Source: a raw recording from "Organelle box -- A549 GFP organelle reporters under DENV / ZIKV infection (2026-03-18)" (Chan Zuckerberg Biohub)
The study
Live A549 human lung adenocarcinoma cells, each well carrying one GFP-tagged organelle marker, were imaged in 3D every 6 hours on a spinning-disk confocal, in two uninfected wells, one Dengue-virus well and one Zika-virus well per marker. The collection allows organelles and cell shape to be compared across these conditions.

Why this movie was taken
It is one uninfected control field (well A1) of 18 with this marker. Left: GFP-tagged MAP4, a microtubule marker, as the archive's maximum projection, which may not span the cells' whole depth; gamma 0.7, and the brightest parts can saturate. Right: label-free phase of the same field, one plane, reconstructed from brightfield. Scale 0.353 µm per pixel. There are only 4 frames, at 0, 6, 12 and 18 h after the first; no virus was added to this well. Cells can move, divide or detach unseen between frames. Bleaching, drift and focus were not corrected. No nuclear or membrane channel is shown. Fields of one well may overlap and are not independent replicates. The field was not chosen for what it shows and may be uneventful.

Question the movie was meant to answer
Without virus, what do the MAP4 signal, cell shape, cell number and cell arrangement look like over 18 h, as a baseline for the infected wells?

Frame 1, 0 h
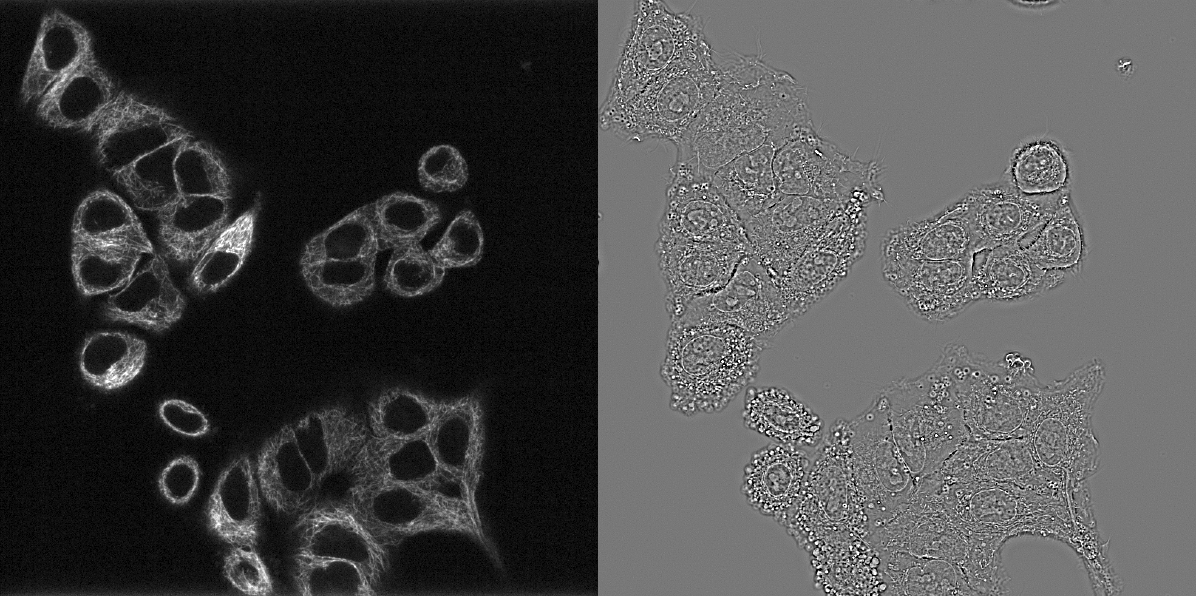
These A549 cells are lung adenocarcinoma epithelial cells that crawl, adhere into islands and divide. Their microtubules give tracks to motors that carry organelles, support cell shape and, in mitosis, rebuild as a spindle. MAP4 binds along microtubules and stabilises them, so its GFP signal reports the polymer network plus how much MAP4 each cell makes. In other work, Zika virus gathered microtubules and other filaments around the nucleus or into cages in hepatoma cells, though not in every cell type tested [PMC10766649]; this virus-free well shows what 18 h of ordinary growth does on its own.

Roughly 30 cells now form three islands by MAP4, but phase shows that the left and lower ones already touch through a thin chain of granule-packed cells, only about 7 µm wide at its narrowest. Nearly all look interphase: MAP4 filaments wrap dark, intact nuclei, mesh through the cytoplasm and run along cell borders, and no spindle is evident. Phase shows thin lamellae reaching past the MAP4 signal, which suggests the projection misses part of the flattest cytoplasm or that few microtubules enter it. A missed part of the depth probably also explains the chain cells with only a narrow MAP4 ring around the nucleus but a wider, granule-packed body in phase; the granules may be lipid droplets or vesicles. A few cells are much brighter, from higher expression or denser, thicker arrays. One rounded cell at the middle island's edge keeps a MAP4 ring around a dark centre, so it is not clearly mitotic; it may be newly divided or loosely attached.

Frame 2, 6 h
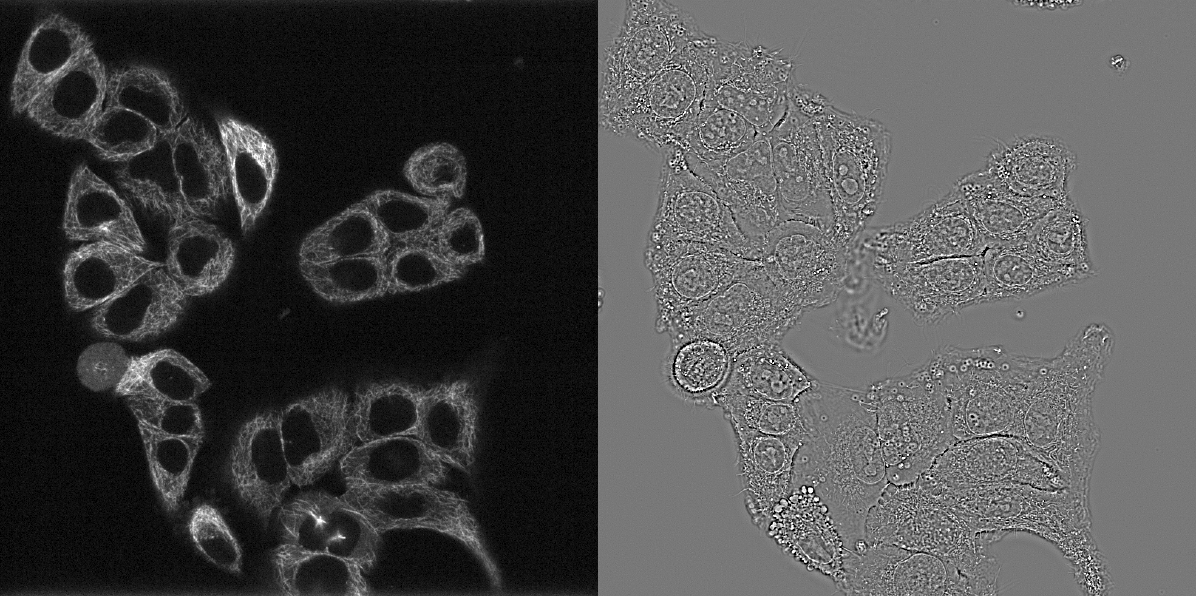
Two cells now look mitotic, so this virus-free population is cycling. In the lower island, a still-spread cell has two bright MAP4 asters beside or over a dark nuclear area, probably prophase, when centrosomes separate and nucleate more microtubules before the envelope breaks down. At the left island's lower edge, a rounded cell with a sharp phase rim has diffuse MAP4, no dark nucleus and only a small central cluster of foci. That fits mitosis: the interphase array is gone, and in other cells mitotic phosphorylation lowers MAP4's affinity for microtubules [PMC7479186]. Much of its spindle may lie outside the projection, and a detaching, dying cell is not excluded.

The left and lower islands have fused broadly: the thin chain between them is now a bridge about 30 µm wide, as its cells spread and a thin lamella fills the gap behind them. Several of these cells now carry broader filament meshes and fewer granules, so they are probably the earlier narrow-ring cells, though identities are uncertain. The rounded cell beside the middle island has flattened and joined it, and the gaps among its neighbours have closed, so its rounding was reversible. The bright cell on the left island's outer edge appears to have crawled about 30 µm along that edge, if it is the same cell. Cell number stays near 30.

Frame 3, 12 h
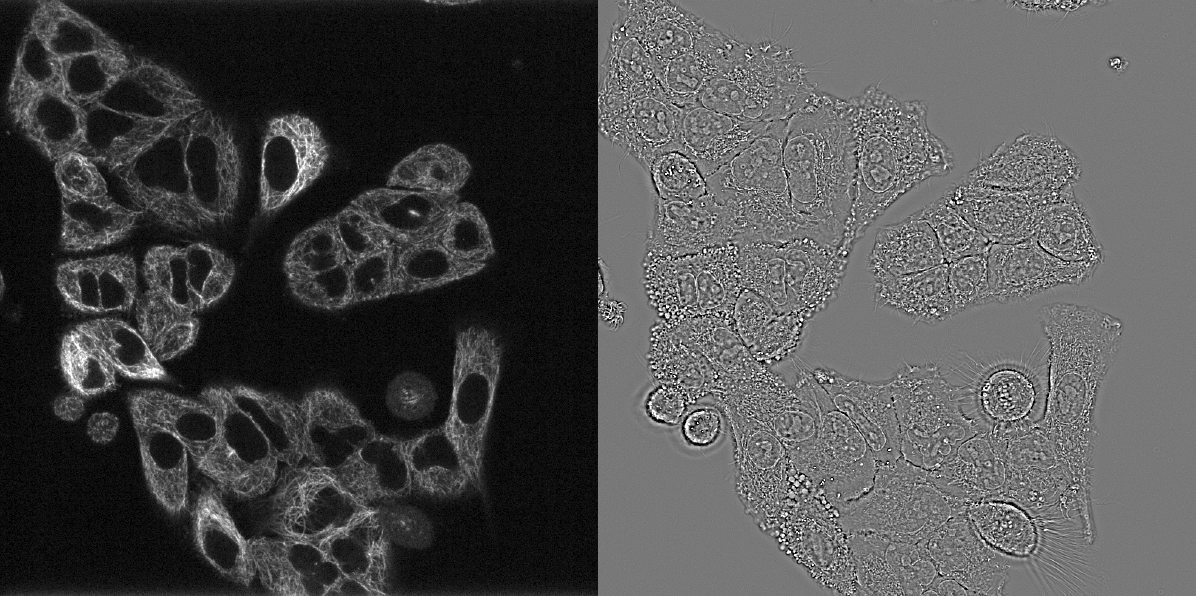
The population has gone through a burst of division, rising from about 30 cells to about 44. In the left island, several places that held one large nucleus now hold two smaller ones divided by a thin MAP4 line, as expected of sister cells with rebuilt interphase arrays. The middle island grew from six cells to about eight while staying compact. Some cells may have entered the field, so not every gain is a division.

Two small rounded cells now sit where the single one was, and their MAP4 is again granular to filamentous, supporting its division. Daughters usually re-spread within hours, so it may have divided late or they may adhere poorly. Beside the lower island, two more cells have rounded up, anchored to the substrate by retraction fibres. Their cytoplasmic MAP4 is dim and diffuse, but short bright rods or foci sit at the centre beside clumped material in phase, so they are probably in mitosis with part of the spindle in view. A middle-island cell has a short bright MAP4 streak over its nuclear area, possibly early spindle assembly or a midbody remnant.

The bright cell at the left island's outer edge has crept farther out behind a broad lamella, still touching its island. It is no longer the brightest: two adjoining cells at the island's lower end, probably sisters, now exceed it. Crawling and spreading thus continue alongside proliferation, all without virus.

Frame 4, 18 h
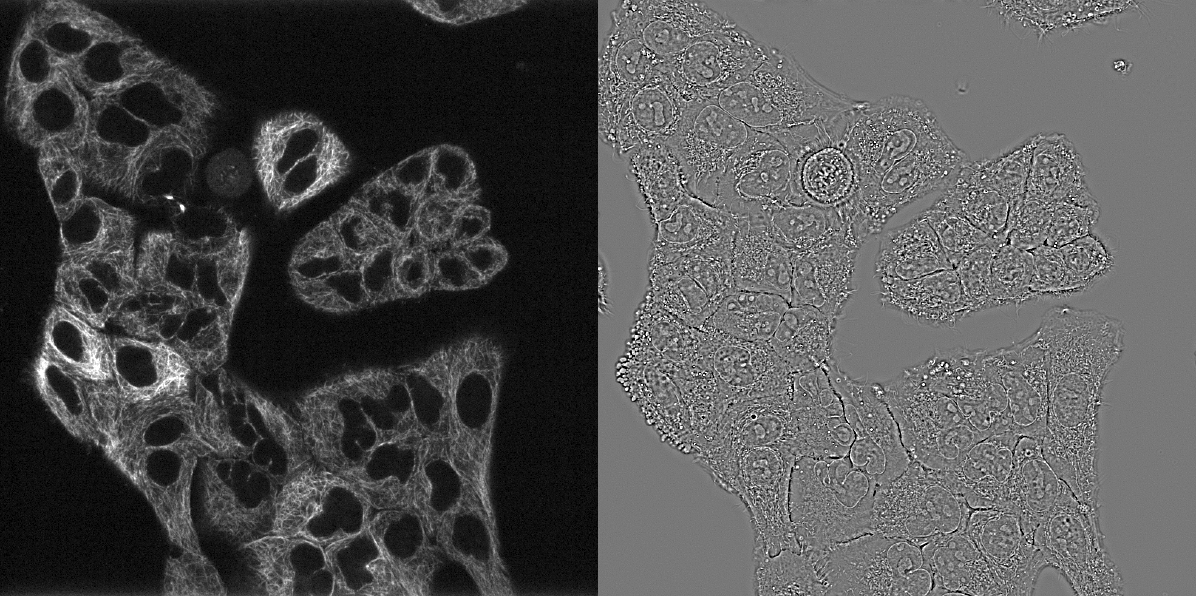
Continued division and spreading have thickened the sheet formed by the left and lower islands: their MAP4 networks now meet across a bridge about 40 µm wide, little wider than at 12 h. The field holds roughly 50 to 55 cells. Some have crawled in, including one at the upper border, but growth from about 30 in 18 h roughly fits the 21 to 27 h reported for A549 cycling or doubling [PMC4964947, PMC2657126].

Within the left island, two intense MAP4 segments flank a small gap between two nuclei, the signature of a midbody: packed microtubules joining sisters before abscission. Both sisters have already flattened around dark nuclei. Beside them, a newly rounded cell has dim, diffuse MAP4 with a few central foci and clumped material in phase, so it is probably in mitosis.

The two rounded cells by the lower island are gone, and spread interphase cells occupy their places, supporting mitosis followed by re-spreading. The small rounded pair has probably flattened too, weakening poor adhesion, though unseen detachment remains possible. The bright cell at the left island's outer edge now has two nuclei separated by a MAP4 line, either sisters or one binucleate cell. The middle island has gone from eight to about 12 cells in only about a tenth more area, so crowding has made them smaller.

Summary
These A549 cells adhere, crawl and divide as cohesive epithelial islands, remodelling their microtubules as they do so. In interphase, MAP4 decorates filaments that wrap the nucleus and fill the cytoplasm. At 0 h about 30 cells, nearly all interphase, formed three MAP4 islands, two of them already touching in phase. By 6 h one spread cell had two bright asters, probably prophase, a rounded cell with diffuse MAP4 was probably mitotic, and the contact between the left and lower islands had widened from about 7 to 30 µm. By 12 h there were about 44 cells, with paired nuclei split by MAP4 lines and two more rounded cells held by retraction fibres, each with central MAP4 rods or foci. By 18 h there were roughly 50 to 55 cells, one sister pair was still linked by a midbody, and those rounded cells had been replaced by spread ones. The middle island doubled from six to about 12 cells while its area grew by only about 45%. Complete divisions fell between frames, so they are inferred.

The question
The movie answers this partly. Without virus, MAP4 stays filamentous around intact nuclei in interphase cells at all four times, while brightness varies strongly between cells from 0 h. Dim, diffuse cytoplasmic MAP4 in rounded cells (6, 12 and 18 h), with small central foci, accompanies probable mitosis, so it should not be taken as infection damage by itself; similar cells appear in two other uninfected fields. Most cells are flat and joined, and some are granule-rich. Number rises from about 30 to 50 or more, cell cover rises from just under half to nearly two thirds of the field, and islands become denser and more connected, with no obvious widespread death. Mean MAP4 signal over cell-covered area rises by about a third, and by a similar amount in those two fields, so a rise alone would not mark infection. Counts are approximate because borders are unmarked and cells may enter or leave. One field cannot set the normal range or show how infected wells differ.

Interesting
1. Several lower-island cells have lobed or clustered nuclear shadows at 12 and 18 h, with matching lobed outlines in phase, and the bright outer-edge cell has two nuclei at 18 h. Failed cytokinesis, segregation errors, imaging stress or excess MAP4 could cause this, and overlapping sisters may explain some. The lobed shapes are clear, but confidence in any cause is low. DNA and membrane dyes, imaged every few minutes in tagged and untagged cells, would separate these.

2. The middle island stays compact, and its cells are smaller than those elsewhere from the start. Its area grew by about the same fraction as its neighbours' (45 to 50%), so it is not simply failing to spread; division outpaced spreading in both. Stronger cell-cell adhesion or weaker edge protrusion could keep its cells small, but that is a guess. E-cadherin and paxillin staining, traction measurements and adhesion perturbation would test it.

3. At 12 h one rounded cell has retraction fibres around most of its edge except where neighbours abut it, while the other is elongated with fibres mainly toward open substrate. In other cells, such fibres help orient the spindle and guide daughters as they re-spread [PMC7614879], so neighbours could bias division direction. The fibres are clear, but their effect is untested here. Spindle-angle imaging on micropatterns, with fibres cut by laser, would test this.

